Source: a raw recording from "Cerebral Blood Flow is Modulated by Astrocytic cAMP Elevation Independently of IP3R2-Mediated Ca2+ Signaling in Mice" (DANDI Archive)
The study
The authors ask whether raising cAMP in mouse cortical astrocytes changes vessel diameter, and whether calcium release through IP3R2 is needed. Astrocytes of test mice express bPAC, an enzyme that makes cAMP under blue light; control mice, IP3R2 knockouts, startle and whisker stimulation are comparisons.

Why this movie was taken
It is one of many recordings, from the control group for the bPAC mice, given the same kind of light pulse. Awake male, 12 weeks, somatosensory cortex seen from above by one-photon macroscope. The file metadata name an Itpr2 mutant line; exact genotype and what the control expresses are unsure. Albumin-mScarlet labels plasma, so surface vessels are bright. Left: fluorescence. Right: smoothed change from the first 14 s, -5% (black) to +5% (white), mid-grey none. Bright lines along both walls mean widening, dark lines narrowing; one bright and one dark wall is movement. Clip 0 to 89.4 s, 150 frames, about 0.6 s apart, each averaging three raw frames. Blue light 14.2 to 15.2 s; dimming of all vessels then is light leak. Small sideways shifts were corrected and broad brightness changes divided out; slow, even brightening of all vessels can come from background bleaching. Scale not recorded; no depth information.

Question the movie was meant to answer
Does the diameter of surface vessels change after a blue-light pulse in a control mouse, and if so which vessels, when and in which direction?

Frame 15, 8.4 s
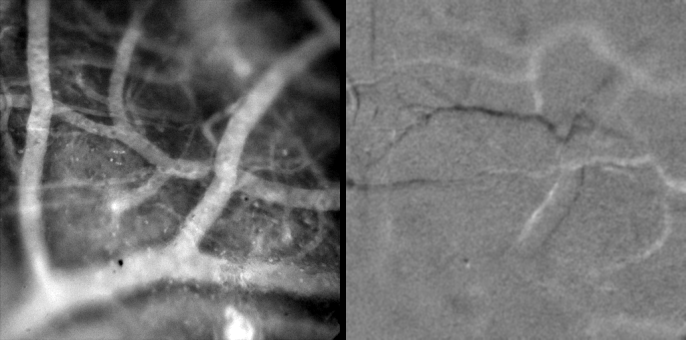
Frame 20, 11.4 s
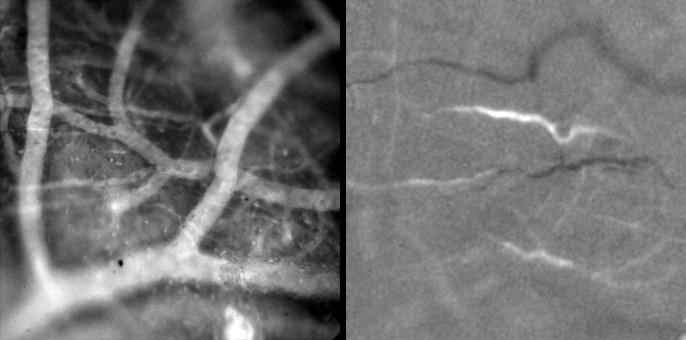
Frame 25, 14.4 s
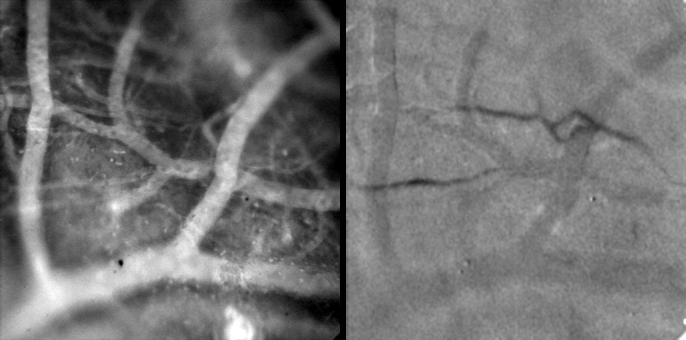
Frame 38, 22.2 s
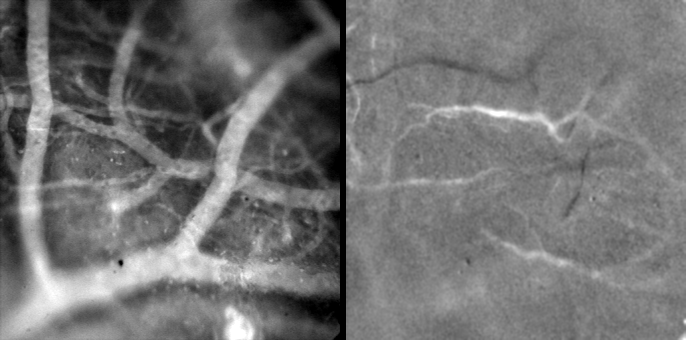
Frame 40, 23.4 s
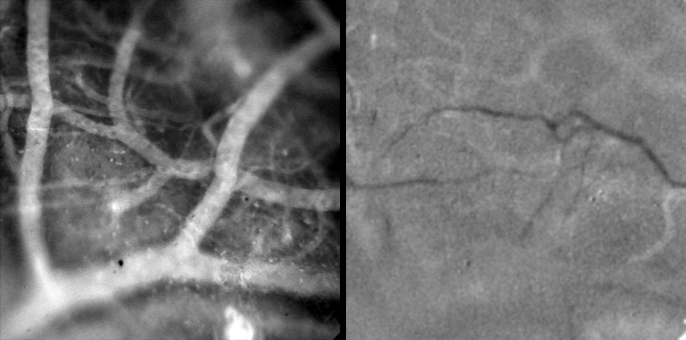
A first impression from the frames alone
Two neighbouring probable arterioles trade plasma-rich blood in opposite phase. Seen: the sinuous branch and arch are bright when the upper crossing branch is dark (8.4, 10.2, 25.2, 37.8, 40.2, 70.2, 88.2 s), and the reverse at 11.4, 22.2, 36.6 and 48.0 s. The notes measured opposite phase with no delay. It is not perfect: at 33.0 s both carry some bright signal. Known: red cells and plasma can divide unequally at junctions in small vessels. Inference: an upstream junction may swing its red-cell partition between daughters, or a watershed between two feeders may move back and forth through the connecting anastomosis. A self-switching junction in pial vessels would be unusual.

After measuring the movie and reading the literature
Neighbouring surface vessels brighten in opposite phase within seconds
In one recording of an awake mouse, two neighbouring thin surface vessels brighten and dim in opposition every few seconds (all 21 bright peaks of one fell while the other was dim), as if plasma-rich blood were shared out between them by turns; the cause is untested, and the blue light did not start it.

What could not be tested comes first: the parent junction is out of view, red cells and flow were not measured, and vessel type is unknown. The mechanism is therefore inference.

What is seen is firm. In this control recording 21 of 21 bright peaks of the upper crossing branch fall while the sinuous branch is below its mean, against 42% by chance; the reverse holds for 16 of 19. The correlation is -0.81, and stays at -0.71 after veins and background are removed. It is not perfect: 74% of all frames have opposite signs. The blue light did not start it.

The two vessels are mirror images and not delayed copies: phase is near 180 degrees from 0.11 to 0.78 Hz. Yet along the upper route the signal is carried. The right end peaks one frame later in 20 of 21 events. The change fills the lumen, has no side lobes of defocus, and is as large as the vessel's mean contrast. Blood of changing composition moving along the vessel fits this best; because red cells absorb the excitation light, bright should mean plasma-rich.

The likeliest cause is changing division of red cells at a junction left of the field. One version fails: the visible connector follows neither branch, so a watershed sliding through it is unlikely. Separate feeders, or an effect of flow speed on brightness, remain open. 'Arteriole' is not shown; the routes converge and lie over large veins, and dural vessels are visible in a sister preparation.

Raw frames came at 5 Hz and were averaged in threes. Simulation shows that a folded heartbeat cannot give the measured delay, but folded breathing with a true half-second delay could. The carriage is real in either case; the apparent rhythm is not secure. Normalisation could not be checked on raw data, though flank subtraction leaves -0.77. Vein lumens and left-vein sharpness correlate partly, which argues for some shared motion or background.

A similar pair appears in 2 of 5 other movies: 13 of 13 peaks in another field of the same mouse, 8 to 9 of 9 in another control mouse. A third control is ambiguous and two bPAC movies show none. Pairs there were chosen as the most opposed.

The nearest opened work is a theory of self-sustained oscillation in loops with a redundant vessel (PMC9270315). Unequal red-cell division is old knowledge; mirror-image alternation within seconds in surface vessels of awake mice was not found in ten searches, with the source paper itself unread.

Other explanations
1. Flow-speed effect on brightness, flow being diverted between the branches without a change in composition (about 15%). For: the sinuous branch changes almost at once along its length. Against: carried fronts in the upper route.
2. Separate feeders driven in opposition by one upstream rhythm (about 15%). Not excluded; feeders are out of view and the visible connector is uncoupled.
3. Moving watershed through the connector (about 5%). Against: a check.
4. Under-sampling by the 5 Hz raw rate and three-frame averaging. A simulation shows it matters for rhythm, not for opposition. A 10.3 Hz heartbeat source with a short true delay (0.03 s) gives a phase that does not grow with frequency, and one with a 0.55 s delay gives the wrong slope; neither fits the measured -25 to -151 deg. A 2.3 Hz breathing source with a real 0.55 s delay does fit, though averaging would keep only about 20-25% of it. So carriage is real either way, but the apparent 0.3-0.6 Hz rhythm may be folded breathing. As sole cause of the opposition: about 5%.
5. Focus or movement (about 3%). For: left-vein sharpness and vein lumens correlate. Against: no side lobes, moving fronts, residual shifts 0.02-0.03 px with r of 0.12 or less, r still -0.71 after removing veins and background.
6. Normalisation artefact (about 2%). Against: survives flank and background removal; neighbouring vessels take either sign.
7. Blue light: present beforehand.

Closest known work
NEAREST: PMC9270315 (opened, passages). Theory: a redundant vessel linking two branches, with plasma skimming and haematocrit-dependent resistance, gives self-sustained flow and haematocrit oscillations; it cites in vivo fluctuations in tumours (Kimura 1996), in vitro ones (Forouzan 2012) and Kiani 1994 (none opened). Same: a loop with a connecting vessel and changing red-cell division. Different: capillary model; here the connector is uncoupled, which does not favour that mechanism. Left as new: mirror-image alternation on a scale of seconds in surface vessels of awake, tumour-free mice.
PMC4552763 (opened, passages): simulations; all red cells can enter one daughter branch. No in vivo alternation.
PMC3790673 (opened, passages): plasma skimming in 50 um channels and the cell-free layer in muscle; no alternation.
PMC3938546 (opened, passages): dural and cortical vessels through thinned skull; diameters and drug response only.
PMC10487464 (opened, passages): same label and group; diameter only in what was read.
PMC7571285, PMC5114676, PMC6941945 (not opened, abstracts): red-cell partition in artificial networks.

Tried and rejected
Half-cycle travel delay instead of inversion: rejected by flat 180 deg phase. Heartbeat folding as the source of the carriage delay: rejected by simulation; breathing folding not rejected. Shared vein or background signal: lowers r from -0.81 to -0.71, does not remove it. Watershed through the visible connector: not supported. Filter halo: present without added spatial filtering. Defocus or motion: profiles and shifts. Light-evoked: present before light. The strongest automatic pairs in 388 lay on a granular edge and were discarded for the network at upper right. The all-pairs shifted null in the main movie and in 380 (-0.73, -0.72) is unreliable, because points given nearly the same shift stay aligned; the single-pair shift test is used instead.

